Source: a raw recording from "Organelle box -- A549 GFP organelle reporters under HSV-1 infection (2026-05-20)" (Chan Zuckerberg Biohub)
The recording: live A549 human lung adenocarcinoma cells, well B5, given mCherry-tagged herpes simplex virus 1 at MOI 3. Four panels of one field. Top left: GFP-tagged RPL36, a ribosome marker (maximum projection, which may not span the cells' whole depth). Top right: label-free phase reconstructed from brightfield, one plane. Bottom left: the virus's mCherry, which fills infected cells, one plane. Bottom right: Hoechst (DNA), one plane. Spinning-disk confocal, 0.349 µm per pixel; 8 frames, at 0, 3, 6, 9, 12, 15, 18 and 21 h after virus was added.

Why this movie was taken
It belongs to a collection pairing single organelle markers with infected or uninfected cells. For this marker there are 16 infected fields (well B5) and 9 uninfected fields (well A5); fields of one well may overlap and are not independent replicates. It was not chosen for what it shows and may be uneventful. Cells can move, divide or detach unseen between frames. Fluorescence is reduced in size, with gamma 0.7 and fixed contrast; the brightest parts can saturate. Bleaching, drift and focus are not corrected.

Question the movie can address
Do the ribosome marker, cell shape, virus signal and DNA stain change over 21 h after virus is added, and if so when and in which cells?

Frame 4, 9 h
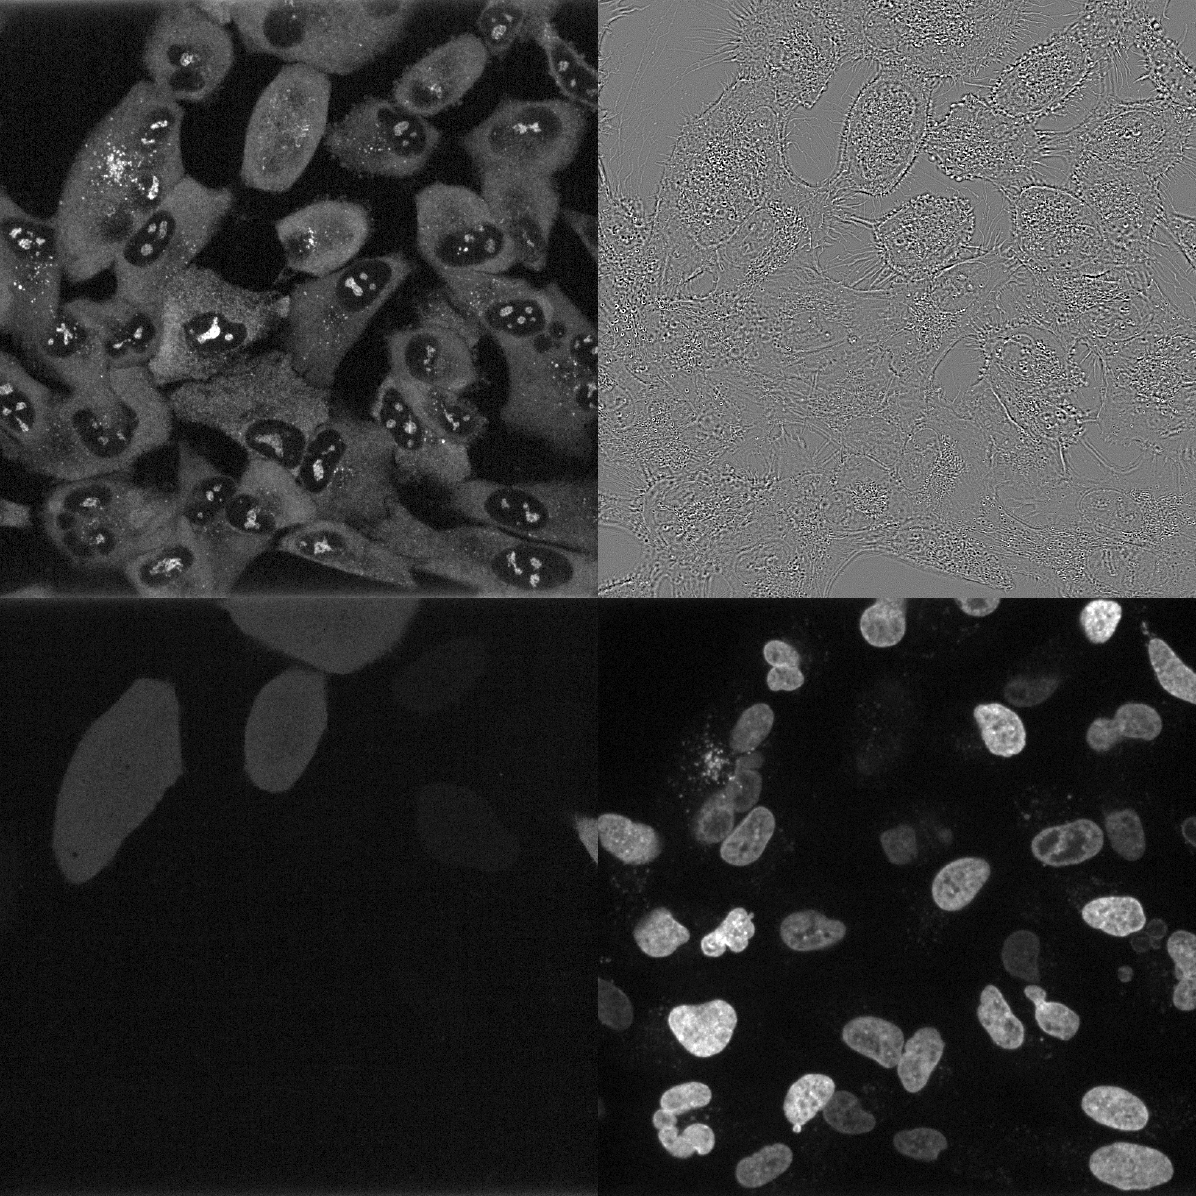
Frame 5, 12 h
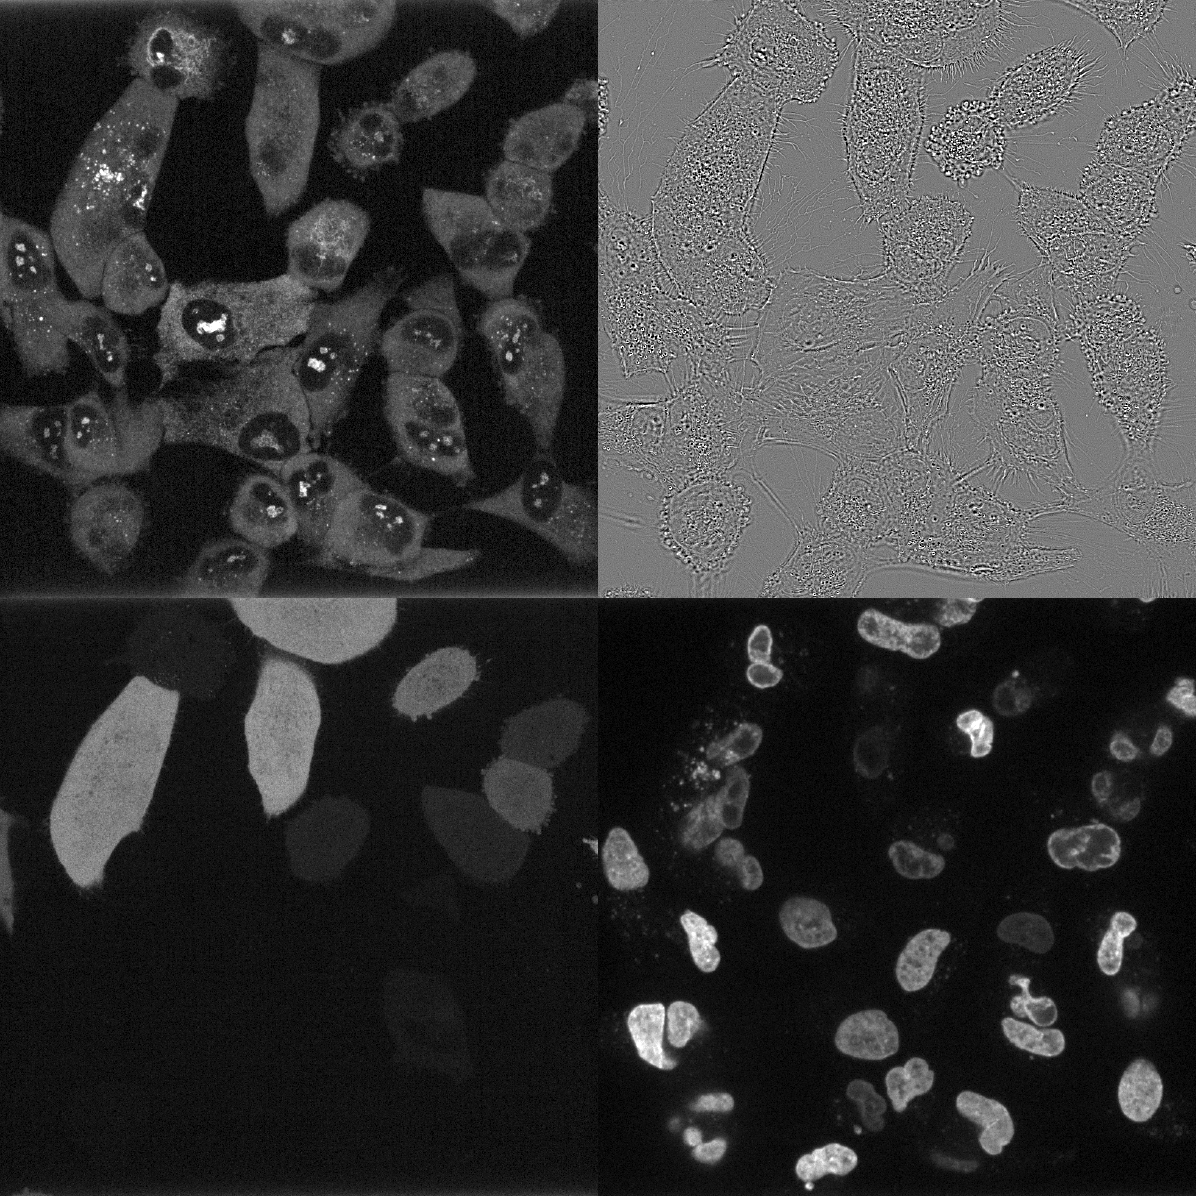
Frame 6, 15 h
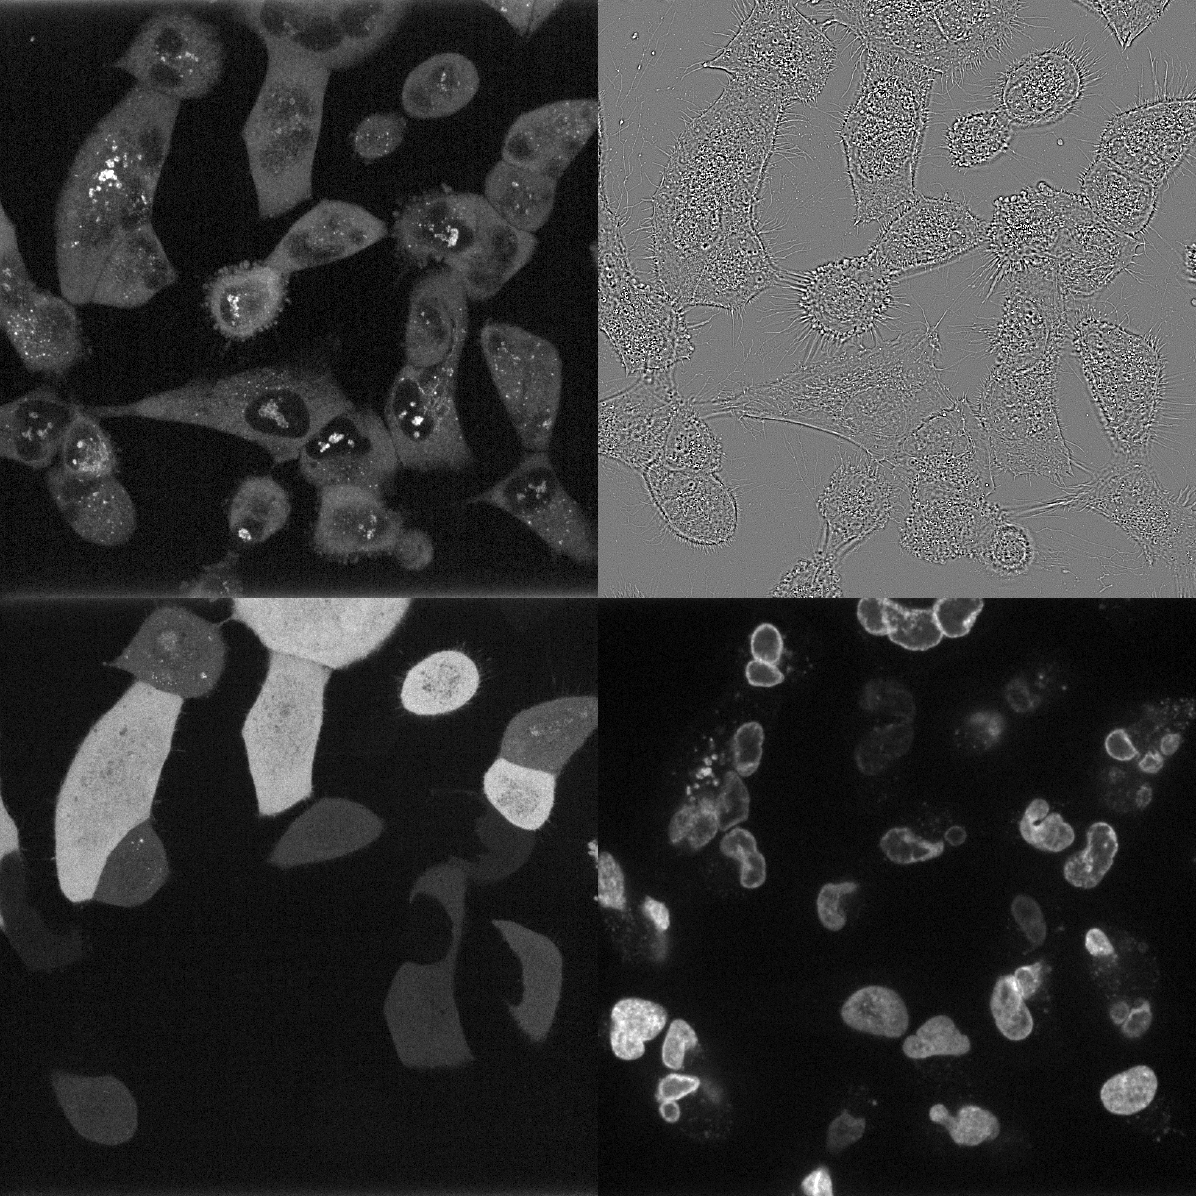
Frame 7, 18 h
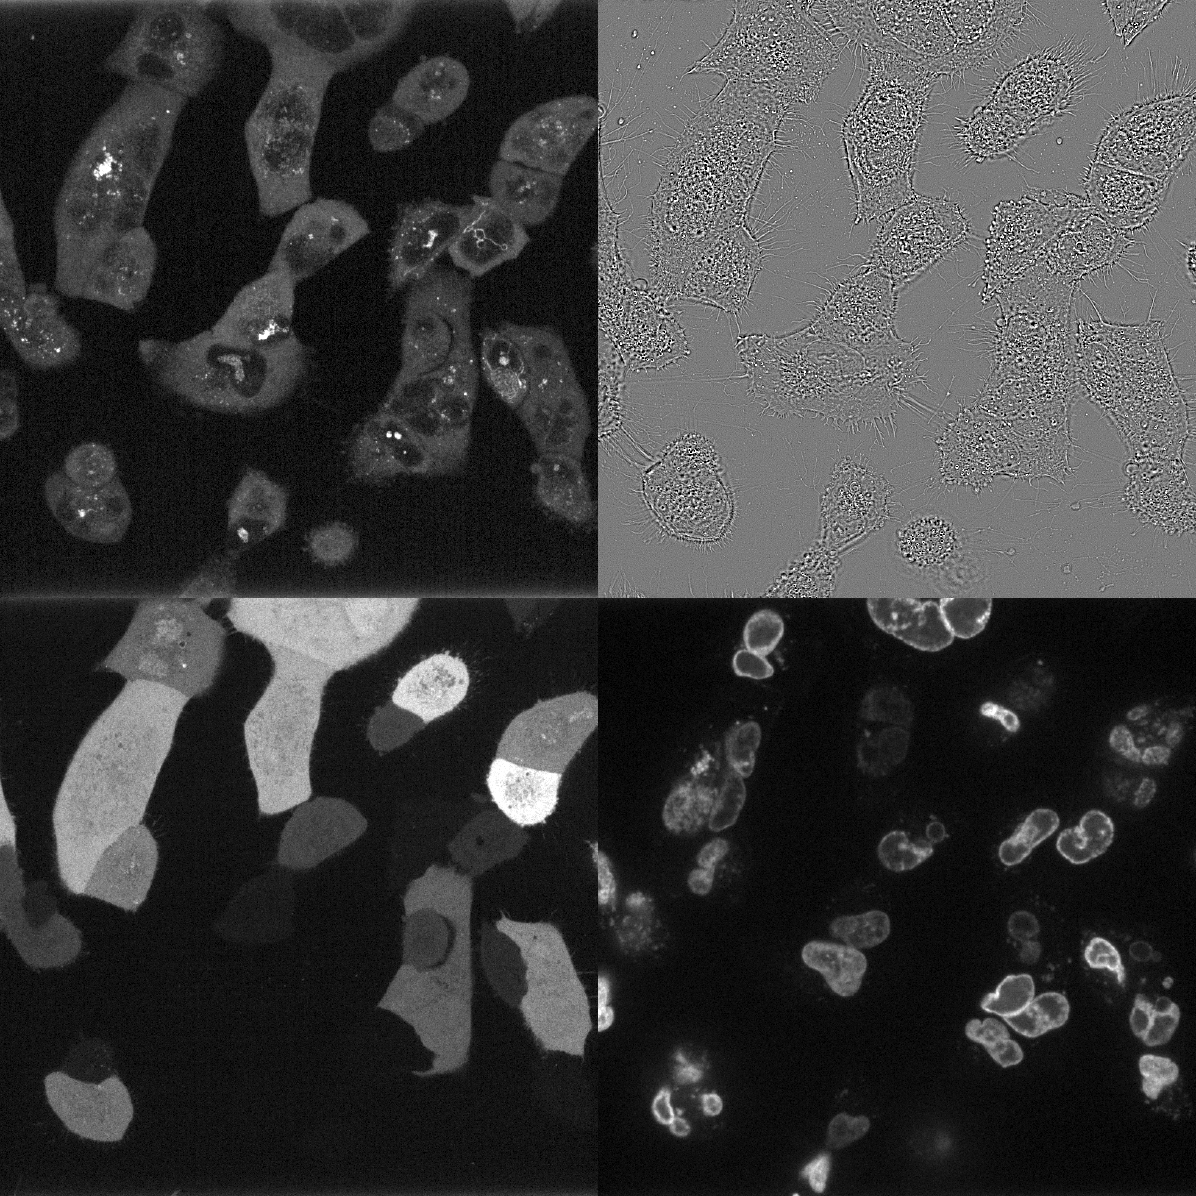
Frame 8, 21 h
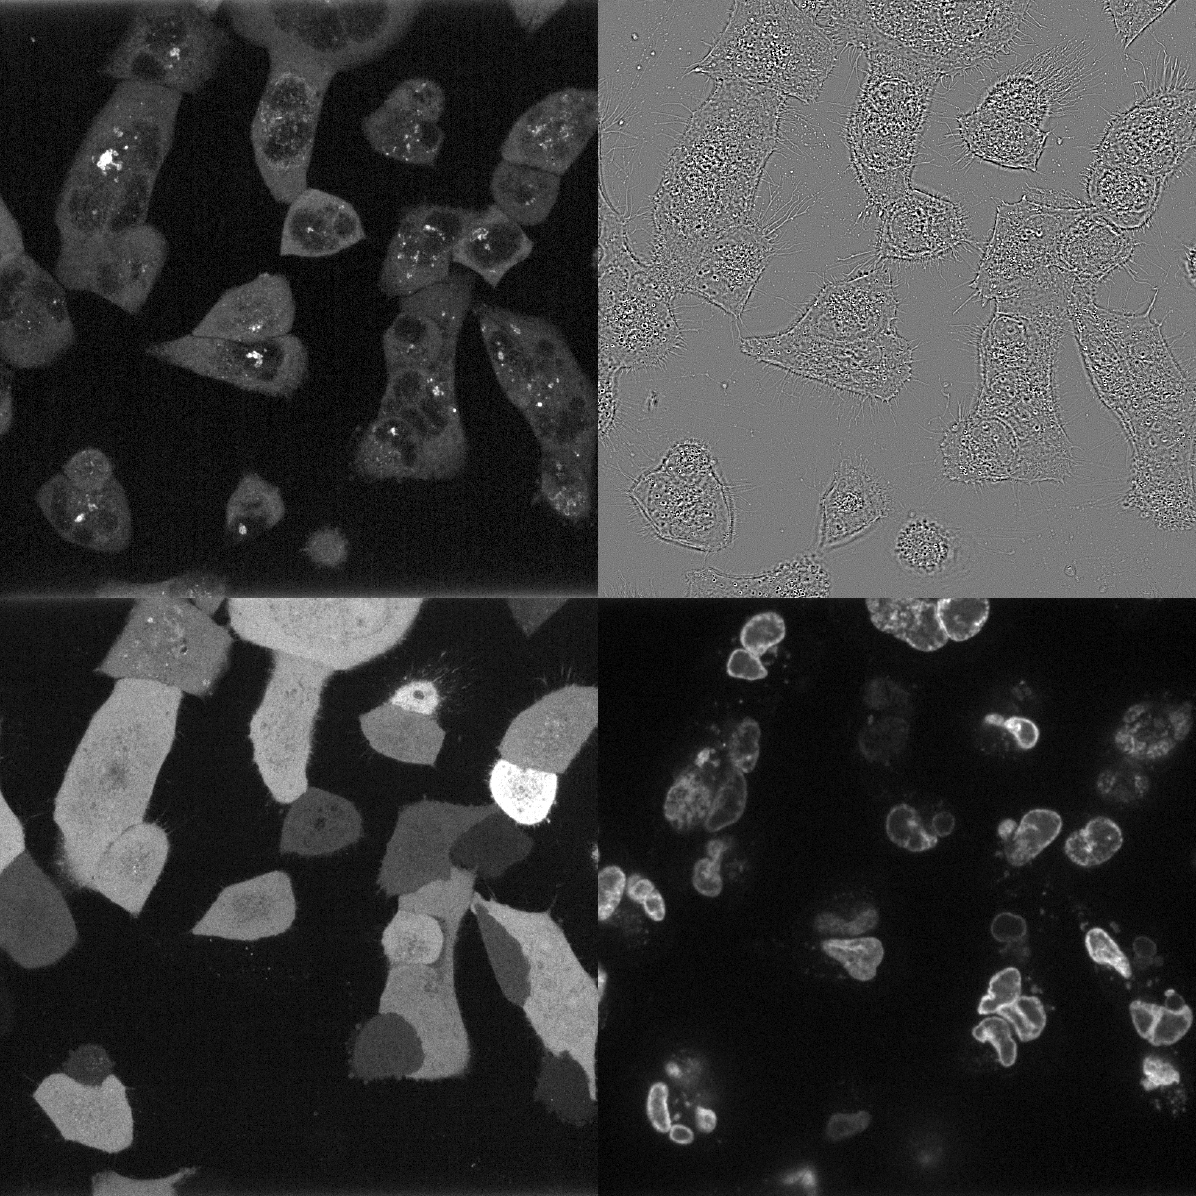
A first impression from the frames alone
Transient perinuclear rim and cytoplasmic mesh of RPL36 in cells with little or no viral reporter. Frames: a tagged ribosomal protein that is otherwise diffuse in cytoplasm and concentrated in nucleoli briefly forms a bright rim around the nucleus and threads running into the cytoplasm. It appears in different cells at different clock times, always while mCherry is faint or absent, and is gone by the next frame; in the right-hand cells puncta replace it. One thread crosses the nucleus and passes its edge, which nucleolar material alone would not do. Inference: this marks a stage of each cell's own infection course. Candidates are ribosomes massing on endoplasmic reticulum and outer nuclear envelope, unassembled RPL36 binding filaments as ribosome assembly fails, or a tag artefact. The background does not predict it.

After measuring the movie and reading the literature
Ribosome-protein threads appear in some herpes-infected cells
In ten hand-picked cells from four herpes-infected fields, a fluorescent ribosomal protein that is normally spread smoothly lined up as threads, a net or a rim near the nucleus, mostly in one 3-hourly frame when the virus's red signal was still weak; I did not see this in two uninfected fields, and what the threads are is untested.

What could not be tested comes first. There is no ER, mitochondrial or filament marker, no GFP-only line and no 3D stack; I made no blinded cell census; and each condition is one well. Cause and mechanism are therefore untested.

RPL36 belongs to the large ribosomal subunit. In the two uninfected fields its GFP fusion fills the cytoplasm evenly and is bright in nucleoli. In some infected cells a rim follows the nucleus, or a net or branched threads spread into the cytoplasm. I saw this in 5 of 5 cells the first reader listed and one more in the main movie, and in four cells of other infected fields: clear in B5_1 and B5_3, weak in B5_0. That is ten hand-picked cells from four of four infected fields, against none seen in ten frames of two uninfected fields. The infected fields gave 255 nucleus detections at 12-18 h, so the pattern is uncommon at any moment.

Measurement supports only part of this. A strict line score rises in 5 of 10 cells; B5_1 scores weakly and four cells score zero. At a looser threshold some cells are no higher than in neighbouring frames. Whole infected and control fields overlap, and infected frames before any mCherry score as high as later ones.

Timing is suggestive only. mCherry was 5.8-31.5 at the mesh frame in 10 of 10, against a background near 5, and rose next frame in 9 of 10, but two rises are small and the sampling disks did not follow the cells. Of the 255 nuclei, 162 were also below 35, and weaker networks sat in two brighter cells (94 and 137) at 21 h. One cell's threads persist as a clump.

The GFP image is a maximum projection that may not span the cell. It could stack layers, lay a thread over a nucleus it does not cross, or make a structure come and go with depth. Looped threads beside uninvolved neighbours argue against projection alone. Low correlation with mCherry and phase argues against bleed-through and folds, but weakly, as those are single planes, and one cell reached 0.22, then 0.51 a frame later.

A rim joined to a net suggests ER, whose condensation round the nuclear rim is cited for HSV-1; the sparse loops could be mitochondria, which branch in HSV-1. Ribosomes, free RPL36 and a tag product cannot be told apart.

The record reports no result. The nearest paper opened, PMC12204162, puts ribosomal proteins in nuclear VICE domains. What is left as new is a cytoplasmic net and rim, not found in the passages read. Organelle markers, an untagged-protein antibody, GFP alone and 10-15 min imaging in 3D would decide.

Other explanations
1. RPL36-GFP on another network, such as mitochondria or intermediate filaments (about 30%). For: B5_1 frame 6 and 490,235 look like looped tubules; HSV-1 mitochondria become elongated and branched (PMC9262197). Against: the rims in the top-left and B5_3 cells do not fit mitochondria, though a filament cage could fit. No marker.
2. Tag or protein-release artefact, e.g. a freed GFP fusion on membranes or in an aggregate (about 14%). No GFP-only control, so untested; it could still be infection-linked.
3. Projection, folding or rounding of thick cytoplasm, or changes in the depth captured (about 8%). The projection could merge layers, place a thread 'across' a nucleus that it only overlies, and make a structure seem to come and go with focus. Against: looped threads and uninvolved neighbours in the same frame; little phase correlation, from one plane only.
4. Redistributed nucleolar or VICE material (about 3% for the cytoplasmic net): nucleolar signal often persists beside it.
5. Bleed-through: unlikely, though 335,230 reaches a correlation of 0.22, and 0.51 one frame later.

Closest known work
Nearest opened: PMC12204162 (selected passages): HSV-1 in HFFs, HaloTag ribosomal proteins move into nuclear VICE domains by 8 h; newly made RPL3 exclusively nuclear, older RPL3 keeps cytoplasmic signal. Same: ribosomal-protein redistribution in HSV-1. Left as new: a cytoplasmic net and nuclear rim in live cells, which the passages read do not report.
PMC9262197 (opened, a check, selected passages): HSV-1 mitochondria elongated and branched; cites ER condensation round the nuclear rim. Same: possible scaffolds, so the network's shape may itself be known. Differs: no ribosome label; ribosomes not resolved.
PMC7948757 (opened, a check, selected passages): organelle remodelling staged per cell by a reporter virus. Differs: no ribosomal protein in the passages read.
PMC6070287 (opened, a check, selected passages): transient translation shutoff and recovery in single HSV-infected cells. Differs: translation and eIF4H, not ribosome location.
PMC9327678 (not opened; abstract): vhs-GFP in juxtanuclear clusters, a viral protein.

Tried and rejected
Two ridge detectors: the first fired on background noise, the second missed visible meshes; neither counts as evidence. A line-shape score returned nothing once and was rerun; it supports coarse threads in 5 of 10 cells, misses fine meshes, and does not separate whole infected fields from controls. The claim that the mesh occurs only in cells with faint or no mCherry was rejected. A strong claim of alignment to reporter onset was narrowed, because most nuclei in those frames were also dim. Folders already decoded for further controls were not used, as the five-movie allowance was spent.

